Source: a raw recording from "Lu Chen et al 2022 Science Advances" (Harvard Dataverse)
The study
Six head-fixed mice were filmed with a miniscope and a behaviour camera while air, heat or von Frey filament stimuli were applied to the face, with whiskers full or removed (six sessions each). The authors' code scores stimuli, whisking and wiping.

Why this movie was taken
It is one routine session of that set, not chosen for its content: awake C57 mouse c2h3 on a wheel, whiskers intact, innocuous hand-delivered air puffs (up to 1 s) to the whisker pad every 20-30 s. Puff times were not deposited; the tool or a fingertip may enter the camera view. Large left panel: one-photon synapsin-GCaMP6f signal in layer 2/3 of barrel cortex, around the C2 barrel, as smoothed local dF/F (brighter = more calcium; black = each pixel's 30th percentile, white = +5.0%), broad background changes subtracted. Vessel outlines there can come from motion or blood volume. Top right: raw fluorescence, same field, half size. Bottom right: the mouse; whisk cycles are not resolved. Excerpt 117.0-149.0 s of 11 min; 160 frames of 0.2 s, each a mean of 4. Brain panels are rigidly motion-corrected; contrast is fixed. Camera sync is approximate, so sub-second lags are unreliable. Pixel size unknown.

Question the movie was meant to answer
Does calcium in the imaged cortex change during an air-puff session, where, and how does any change relate to the mouse's visible behaviour?

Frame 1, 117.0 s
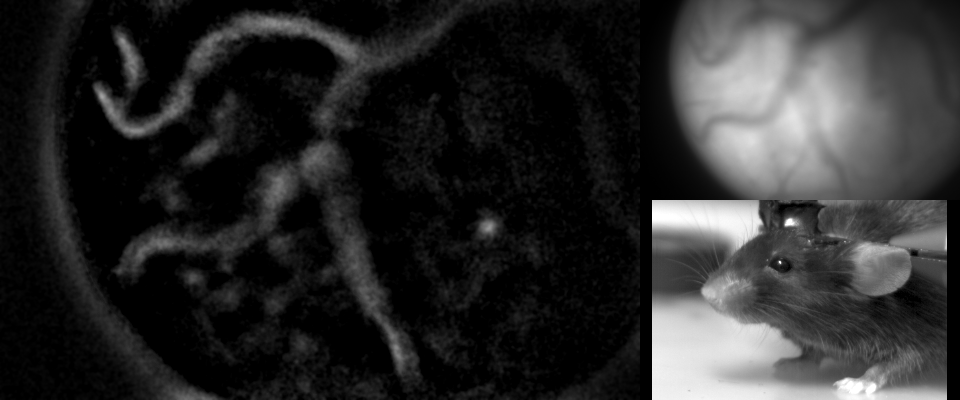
The whisker-to-barrel pathway of an awake mouse is being filmed at both ends. When a whisker bends, trigeminal afferents fire and relay through the brainstem and thalamus to barrel cortex, where each large whisker has its own column. Layer 2/3 neurons there combine that touch input with signals about whisking, posture and arousal, and they usually fire sparsely. Synapsin-driven GCaMP6f reports the calcium that enters as neurons spike, rising within tens to hundreds of milliseconds and fading over roughly a second or less. One-photon light also blends somata with out-of-focus neuropil. An air puff deflects many whiskers at once, so it could recruit a broad patch around C2, while any facial or body movement it provokes could add activity of its own.

For now the cortex is mostly quiet. One compact spot, probably a single active neuron or small cluster, stands out to one side of the branching vessels, with only faint patches among the vessels on the other side. The vessels are the strongest signal, but they probably reflect blood volume, which changes light absorption, or slight brain motion rather than neuronal calcium. The mouse stands with its eye open, whiskers spread and a forepaw on the wheel, with no puff tool evident near its face.

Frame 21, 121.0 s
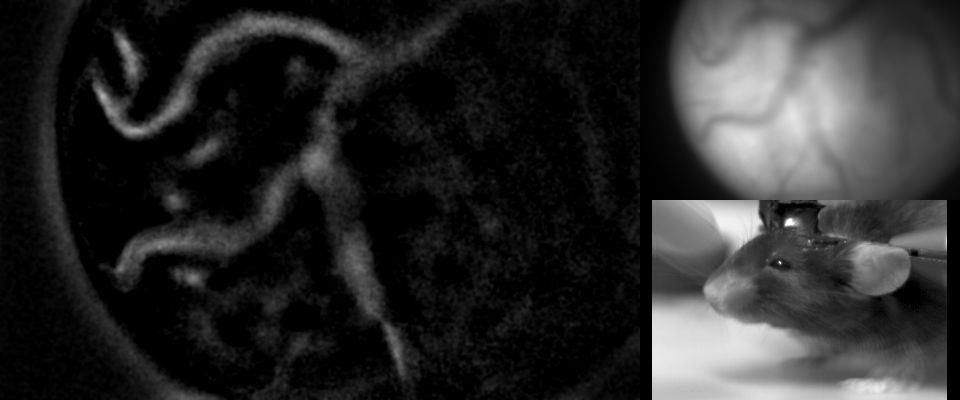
The mouse is startled out of stillness at the end of this interval, probably by a puff. It holds one posture through 120.8 s, even as a fingertip or tool enters the view at 120.6-120.8 s. By 121.0 s the object is beside the snout, the eyelids have half closed, and the whiskers, forepaw and body blur with movement. The squint fits a trigeminal blink reflex, in which facial afferents drive eyelid motor neurons through the brainstem without needing cortex, though airflow reaching the eye or a general startle could also explain it.

Barrel cortex has been changing on a small scale before this. The isolated active spot halved in about two seconds and kept sinking while the mouse stood still, so its firing probably subsided on its own. Between the vessels, two small spots appeared from about 119.6-120.0 s, before any visible movement, suggesting ongoing activity. Another, beside the lower vessel branch, starts brightening at 120.6 s, as the object enters and before the body moves, so alerting or early airflow could explain it as well as touch; loose camera timing leaves that open.

The raw image begins to brighten across the whole field at 121.0 s. The local dF/F panel subtracts broad changes, so its lack of a broad rise cannot show that the cortex failed to respond.

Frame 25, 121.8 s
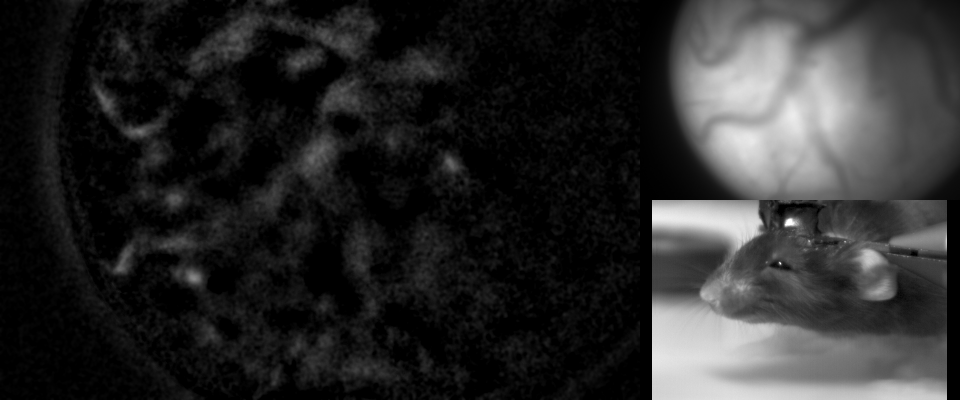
The mouse completes a whole-face defensive response that begins to relax as the stimulus ends. Its eyelids shut by 121.2 s, the ear swings back and stays folded, and the eye partly reopens at 121.8 s as the fingertip or tool leaves the snout. Brainstem facial motor neurons drive both eyelid and ear muscles, so a startle or a puff reaching the face fits. Blurred forelimbs suggest the mouse is also stepping.

Barrel cortex changes on two scales. Raw fluorescence jumps by about 9% of its displayed brightness between 120.8 and 121.4 s in every part of the field, over the vessels too. That could be broad neuropil calcium from touch, movement or arousal, since one-photon light blurs it everywhere, but blood or focus changes may add to it: in mice expressing inert GFP, running onset alone changes visual-cortex signal by roughly 1% (PMC12119086). Because the jump coincides with the first movement, it cannot be assigned to touch.

Locally the change is modest. The spot beside the lower vessel branch persists, which supports local calcium activity rather than a momentary shift, and by 121.8 s a compact spot appears across the vessels. The vessels begin to darken relative to their surroundings from about 121.4-121.6 s, which could be dilating vessels absorbing more light or brain movement, so the faint diffuse patches among them are less trustworthy than the spots.

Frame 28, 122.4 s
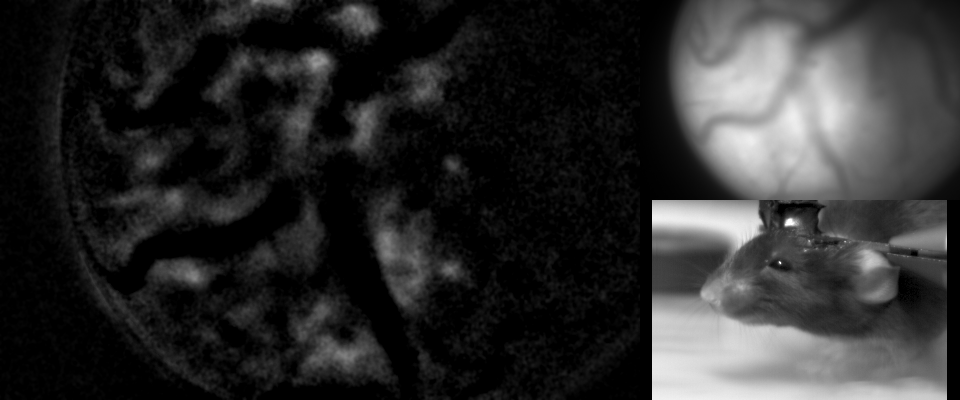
Barrel cortex gains a few locally active patches while its vessels darken, and the mouse moves on from defence. The clearest patches lie along the far side of the lower central vessel and near the field's lower edge. Both brighten in raw fluorescence too, by roughly 6-8% over 0.6-0.8 s, which favours neurons and their neuropil. The paler glow between the vessels is different: raw brightness there barely changes while the vessels beside it darken, so much of it probably comes from subtracting a background that the vessels pull down. Meanwhile a spot across the vessels dims and another emerges nearby by 122.2 s, so active sites are changing as well.

The eye reopens and blurred forelimbs suggest continued stepping with no tool near the face, although the ear stays folded. Delayed touch processing, self-generated whisker input, locomotion and arousal could all contribute.

The vessels turn into sharp dark bands, and the patch on their junction breaks up, so that patch was probably vascular or motion-related. In the raw image the lower branch is both darker and about 6% wider than during stillness by 122.4 s, changing smoothly over about a second. Dilation after the startle, through neurovascular coupling or arousal, therefore fits better than a sudden brain shift, though some movement could add to it.

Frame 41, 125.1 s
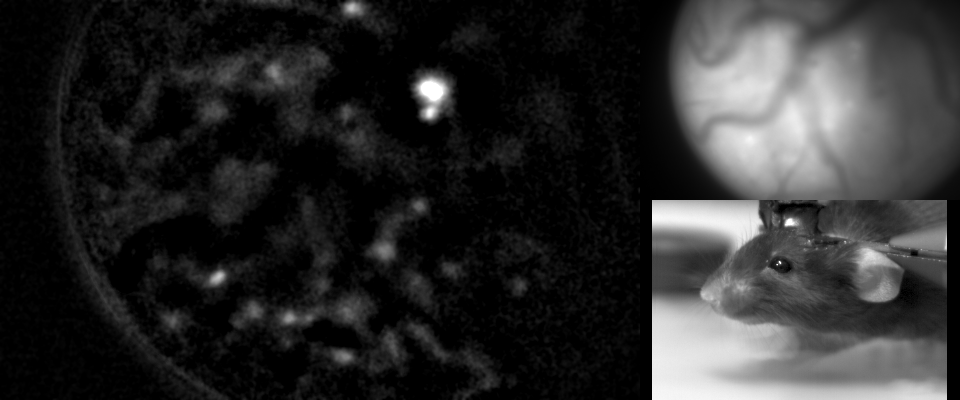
The mouse wipes its face about two seconds after the probable puff, as barrel cortex shifts from a diffuse pattern to a few strongly active sites. A forelimb lifts beneath the jaw at 122.8 s, and at 123.2 s a blurred paw sweeps over the cheek between eye and ear while the eye half closes. By 123.4 s the paw is down and the eye open. A single stroke fits an aversive or cleaning response to the face, and it adds cheek and perhaps whisker touch of the mouse's own making. Stepping then becomes clear, with the forepaw reaching and landing.

Across the vessels, a faint patch resolves into two adjoining spots by 123.2 s, exceeds the display ceiling by 124.2 s and stays there at 125.1 s. GCaMP6f would fade within about a second of firing ending, so this pair, probably a few neurons, must keep spiking. The site along the central vessel instead peaks near 123.6 s and dims. These different time courses argue against motion or a shared background change and for separate local populations. The pair outlasts the wipe, so self-generated whisker input, locomotion or arousal could sustain it better than brief touch alone.

The diffuse glow peaks at 123.2-123.8 s, when raw brightness of the same tissue is falling, so it is mostly background subtraction around dark vessels. Bands and glow fade together by 125.1 s, and the lower branch, about 10% wider at 123.2-123.6 s, narrows again, consistent with a passing dilation.

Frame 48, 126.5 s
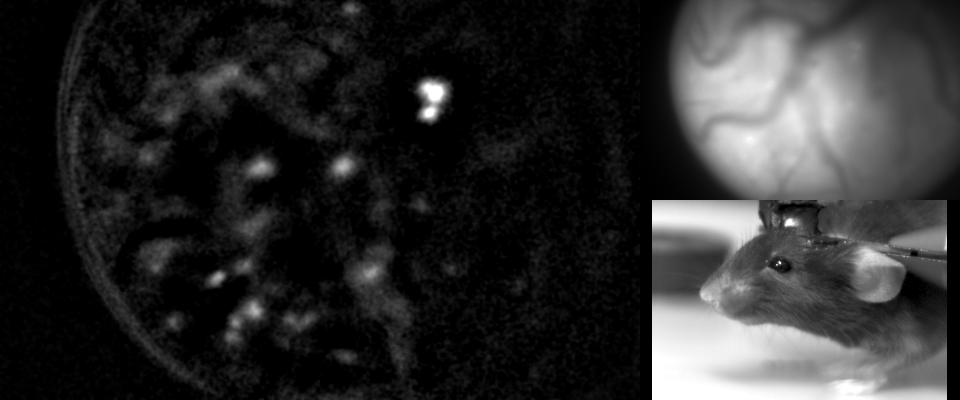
The mouse is now clearly running or walking, and barrel cortex keeps changing its active sites about five seconds after the probable puff. A forepaw reaches forward, passes beneath the body and reaches forward again by 126.3 s, supporting the stepping inferred earlier from blur. The eye stays open with no tool near the face, but the ear is still partly folded, so facial defence has eased without fully ending.

Two compact sites between the vessels emerge almost together from about 125.5 s and strengthen through 126.5 s, while a small spot beside the central vessel fades. The pair across the vessels remains active, although its larger member shrinks slightly, suggesting that firing there is starting to ease. Such separate time courses fit small neuronal groups turning over during sustained movement. Self-generated whisker input, locomotor signals or arousal could drive them, and in other mice running with whisking raises activity in most layer 2/3 barrel-cortex neurons without any touch (PMC6565743). Their timing does not visibly follow individual steps.

The elongated glow near the lower central vessel changes shape along that vessel, so motion or blood volume may explain it better.

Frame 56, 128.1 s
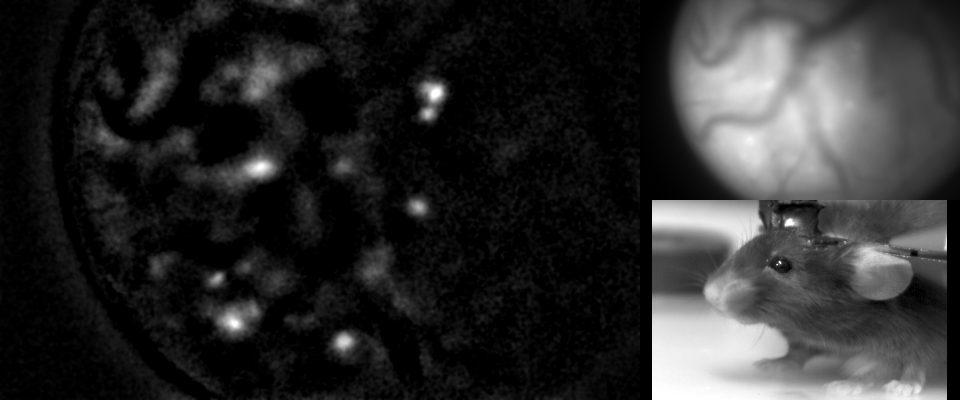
Barrel cortex keeps handing activity between small sites as the mouse steps, about seven seconds after the probable puff. A spot on the far side of the central vessel rises between 126.7 and 127.3 s and is fading by 127.9 s. The same place was bright near 124.2 s, so this is probably a second firing episode of one small group. The long-lasting pair beyond it dims gradually, so its firing is probably easing. The two sites that emerged together between the vessels now diverge, one fading as the other brightens, which suggests separate drives. Another, near the field's lower edge, begins to grow by 127.5 s.

The vessels outline brightly around 127.1-127.5 s, then turn dark by 127.9 s as the optical rim also flips from bright to dark. The raw image dims by about 4% across the whole field over the same second, and the rim tends to follow that overall brightness, so the rim alone does not reveal brain movement. A brief rise in blood volume, a focus change or a fall in broad calcium could each dim the field, making the late diffuse glow and shared spot brightening less trustworthy.

The forepaws look sharper at 128.1 s, perhaps slowing or between steps; the eye stays open with no tool visible, and the ear has opened out again.

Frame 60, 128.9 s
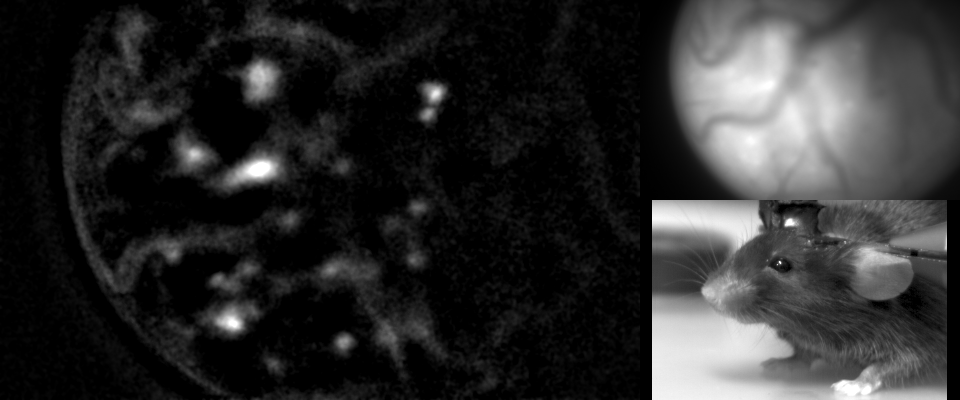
The mouse pauses, but activity in barrel cortex does not stop with its steps. One forepaw stays planted from 128.3 s, settling my earlier "slowing or between steps" in favour of a pause. The eye stays open with no tool visible, and the whiskers look fanned and sharper at 128.9 s, so they may be briefly still or moving little.

Three neighbouring sites between the vessels strengthen over 0.6 s: an elongated one that was already bright, a diffuse patch that condenses, and a faint one that becomes a distinct spot. Meanwhile, the small site across the central vessel and the one near the lower edge dim at roughly GCaMP6f's decay rate. These opposite trends favour local firing changes, perhaps from posture, whisker input or lingering arousal, over stepping alone.

The vessels and optical rim turn bright by 128.9 s while raw fluorescence rises by about 4% across the field, with almost no sideways shift of the image. Lower blood volume, a focus change as the brain settles, or a broad calcium rise could each do this. The shared rise may have sharpened the growing patches, so their size is uncertain.

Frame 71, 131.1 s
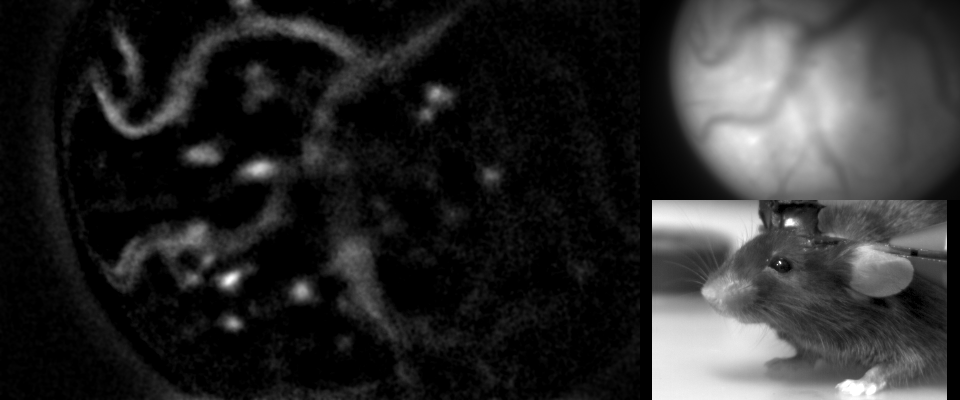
Barrel cortex winds down as the mouse stays still, though a few small neuronal groups become newly active. The forepaw remains planted, the eye open and no tool is visible. The upper patch between the vessels and the long-lasting pair across them dim over about two seconds. The elongated site and the one near the lower edge also weaken but persist. Raw fluorescence falls with them, by about 5% across the whole field between 129.1 and 131.1 s, so the wind-down is broad as well as local. This is slower than GCaMP6f decay after an abrupt stop, so firing probably tapers as movement-related drive or arousal ebbs. In other mice whisker-pad movement outlasts walking by several seconds (PMC10238096), which unresolved whisking here could match.

Against that decline, a site beside the lower vessels brightens from 130.3 s, and two spots emerge by 130.7 s, one of them across the vessels. With no matching visible movement, they may reflect ongoing activity or unresolved whisking.

The vessels become continuous bright bands while the optical rim fades, and the lower branch is back to its pre-puff width. Blood volume probably falls after locomotion, reducing absorption, although focus and background subtraction could still contribute.

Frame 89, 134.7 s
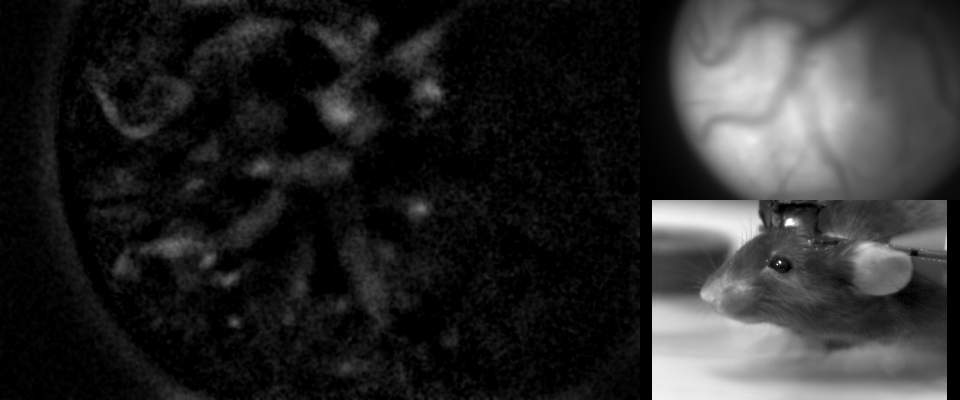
Barrel cortex quiets through the pause, then changes its active sites as the mouse starts moving again. While the forepaw stays planted through 133.5 s, most earlier spots dim gradually, including the long-lasting pair across the vessels. Raw fluorescence of the whole field also sinks, by 132.7 s about 10% below its level at the stop and back near its pre-puff level, which suggests that a broad movement- or arousal-linked signal has drained away. Quieting is not uniform: a spot beside the central vessel appears by 132.3 s without visible movement, then weakens, which fits brief ongoing activity or unresolved whisking.

At 133.9 s the forepaw and trunk blur, and by 134.7 s the paw has left its place and the trunk is stretched low in stepping. With the eye open and no tool visible, this looks self-initiated, though an unseen puff is possible. By 134.7 s the larger member of the pair brightens again, less strongly than before, and another spot appears across the vessels. Renewed activity at a site also active during the earlier bout suggests a movement- or arousal-sensitive group, although it outlasted that bout's steps.

The vessels darken gradually relative to nearby tissue from about 134 s, which blood-volume change can explain, though movement may add to it. The new patch near their junction is therefore less trustworthy.

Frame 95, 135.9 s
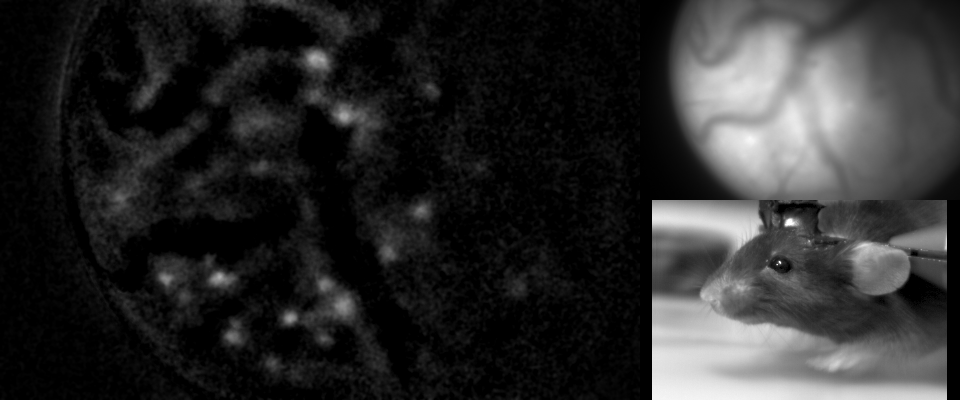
Barrel cortex recruits a new set of small neuronal groups as the mouse resumes stepping. The forepaw plants at 134.9-135.1 s, then sweeps away and returns repeatedly, with the eye open and no tool visible, which supports a self-initiated bout. Raw fluorescence climbs about 5% across the field between 133.9 and 135.5 s, so a broad rise accompanies running even with no object near the face. Several compact sites between the lower vessels strengthen from about 135.1 s through 135.9 s, and another above the vessel junction emerges by 135.5 s. Of the two spots across the vessels, the upper fades while the lower dims only slightly. These opposite trends suggest local firing changes, perhaps driven by self-generated whisker input, locomotor signals or arousal, with no visible lock to individual steps.

The vessels become broad dark bands by 135.9 s, two seconds after movement began, resembling the sequence at 122.4 s. The lower branch again darkens and widens, by about 6%, over that time. Locomotion dilates arteries in limb somatosensory cortex of other mice, measured three to four seconds after onset (PMC7556878), so dilation is the likelier reading, with smaller motion or focus effects possible. The junction patch I distrusted at 134.7 s persists as a compact spot while the vessels reverse, making calcium likelier.

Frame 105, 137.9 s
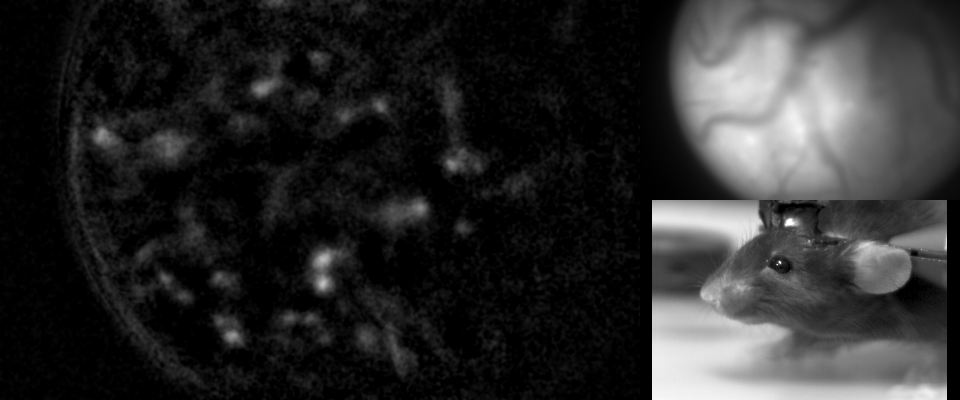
Barrel cortex shifts activity to different small groups while the mouse keeps stepping, with its eye open and no tool visible. Across the central vessel, one site appears by 136.3 s, peaks around 136.9-137.3 s, then dims and broadens into a close pair. Its neighbour fades until 136.5 s and brightens again by 136.9 s, suggesting a second firing episode. A pair beside the lower vessel grows clearer and stays bright, while several sites between the lower vessels weaken. By 137.9 s, new spots emerge near the optical edge and above the vessels. These separate time courses fit locally varying drive during locomotion or whisking better than one shared arousal signal, although arousal could enable them all.

The dark vessel bands and much of the diffuse glow fade together by 137.3 s despite continued stepping, consistent with passing dilation or a motion or focus change. The junction spot dims alongside them, so my 135.9 s case for calcium there is less secure.

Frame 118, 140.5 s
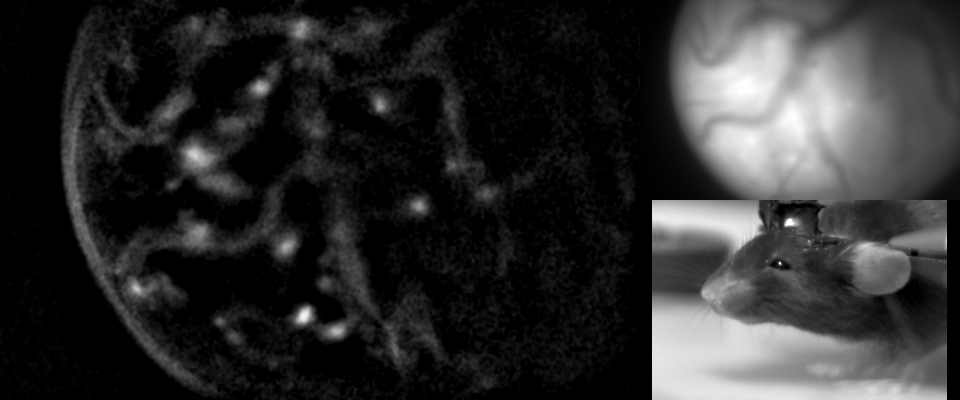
Barrel cortex hands activity to another set of small neuronal groups during stepping, and the mouse then narrows its eye. The pair beside the lower vessel dims over about two seconds, while a site just below it strengthens from 138.3 s, exceeds the display ceiling by 139.7 s and is joined by a neighbour. These opposite trends among close neighbours argue for local firing changes over motion. Across the vessels, one spot brightens abruptly at 140.1 s and is already dimming by 140.5 s, probably a short firing episode. Two sites between the vessels grow more gradually from about 139.1-139.7 s, before the eye changes.

The eye starts narrowing at 140.1 s and holds a partial squint at 140.5 s, about 19 s after the probable first puff. With no tool at the snout and the ear not folded, this could be a trigeminal blink reflex, a spontaneous blink, or caution toward a hand the mouse can sense before the camera shows it.

Raw fluorescence rises about 5% over the whole field between 139.7 and 140.5 s, as the eye narrows and with stepping already under way. Alerting could drive such a broad calcium rise, though focus or illumination could contribute. The vessels and optical rim brighten with it, so they need no separate cause, and the sudden strengthening of the upper patch between the vessels cannot yet be called a touch response.

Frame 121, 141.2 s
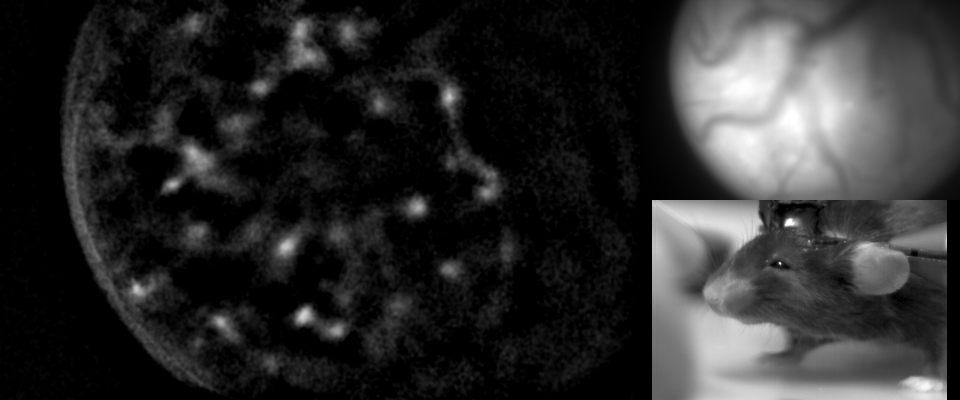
A hand or tool now comes toward the mouse's face while barrel cortex is already at a broad high and changes its active sites. A pale, blurred object enters ahead of the snout at 140.7 s and looms large by 141.2 s. The partial squint was already present, so it could be anticipation of the approach, early airflow or a spontaneous narrowing. It persists without closing and the ear stays unfolded, unlike the full defence at 121 s, so a puff has probably not yet struck. A forepaw appears planted from 140.9 s, suggesting that stepping slows.

Raw fluorescence peaks across the field at 140.8-141.0 s, about 8% above its level two seconds earlier and the highest so far. It therefore leads any full defensive response, which favours alerting or anticipation over whisker deflection as a drive, unless light reflected from the hand or a focus change adds to it.

Across the vessels, a compact spot emerges at 140.9 s and persists, while another strengthens near the lower edge and the long-bright lower site dims. These opposite trends fit local firing changes from posture, whisking or alerting. Two other brightening sites lie along the far vessel, so they are less certain. The bright vessel bands largely vanish within 0.6 s as the whole-field rise levels off, and the upper patch between the vessels weakens too, so its earlier surge may have been partly optical.

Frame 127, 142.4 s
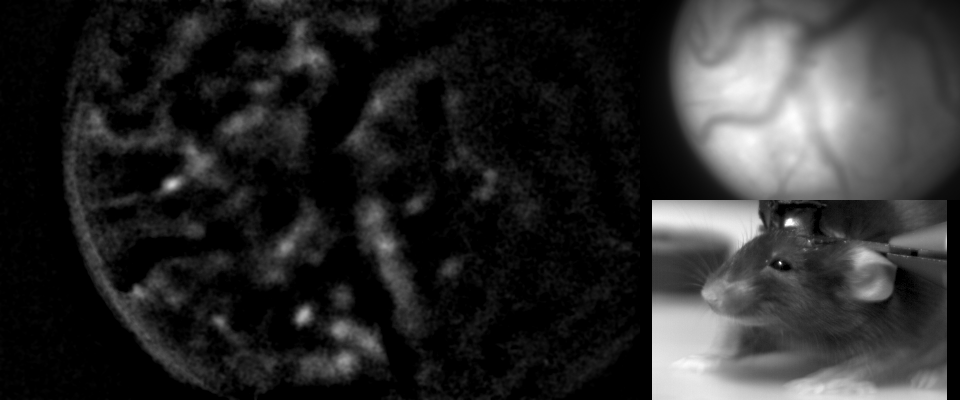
The mouse now makes a second whole-face defensive response, about 20 s after the first, so a puff probably arrives around 141.4 s. The partly narrowed eye shuts by then and stays shut through 142.0 s, while the ear begins to turn at 141.6 s and folds sharply by 142.2-142.4 s. As the hand withdraws, the eye reopens from 142.2 s, the whiskers reappear fanned and the forepaws reposition, with no paw stroke over the face this time. This fits brainstem reflex circuits held active by continued facial input or threat, and supports my earlier view that no puff had yet struck.

Barrel cortex adds no further abrupt, field-wide rise as the eye shuts. Raw fluorescence was already high from the approach and drifts slightly down, so a puff response could be masked by that earlier rise. Several spots across the vessels fade, mainly after 141.8 s, while a compact site by the junction and one near the lower vessels stay bright. A band along the central vessel and a patch near the lower edge grow over about a second, at the places that brightened after the first startle. That recurrence suggests a change linked to the startle or its movement, perhaps neuronal. But the band follows a darkening vessel, so dilation, brain movement or background subtraction could equally produce it.

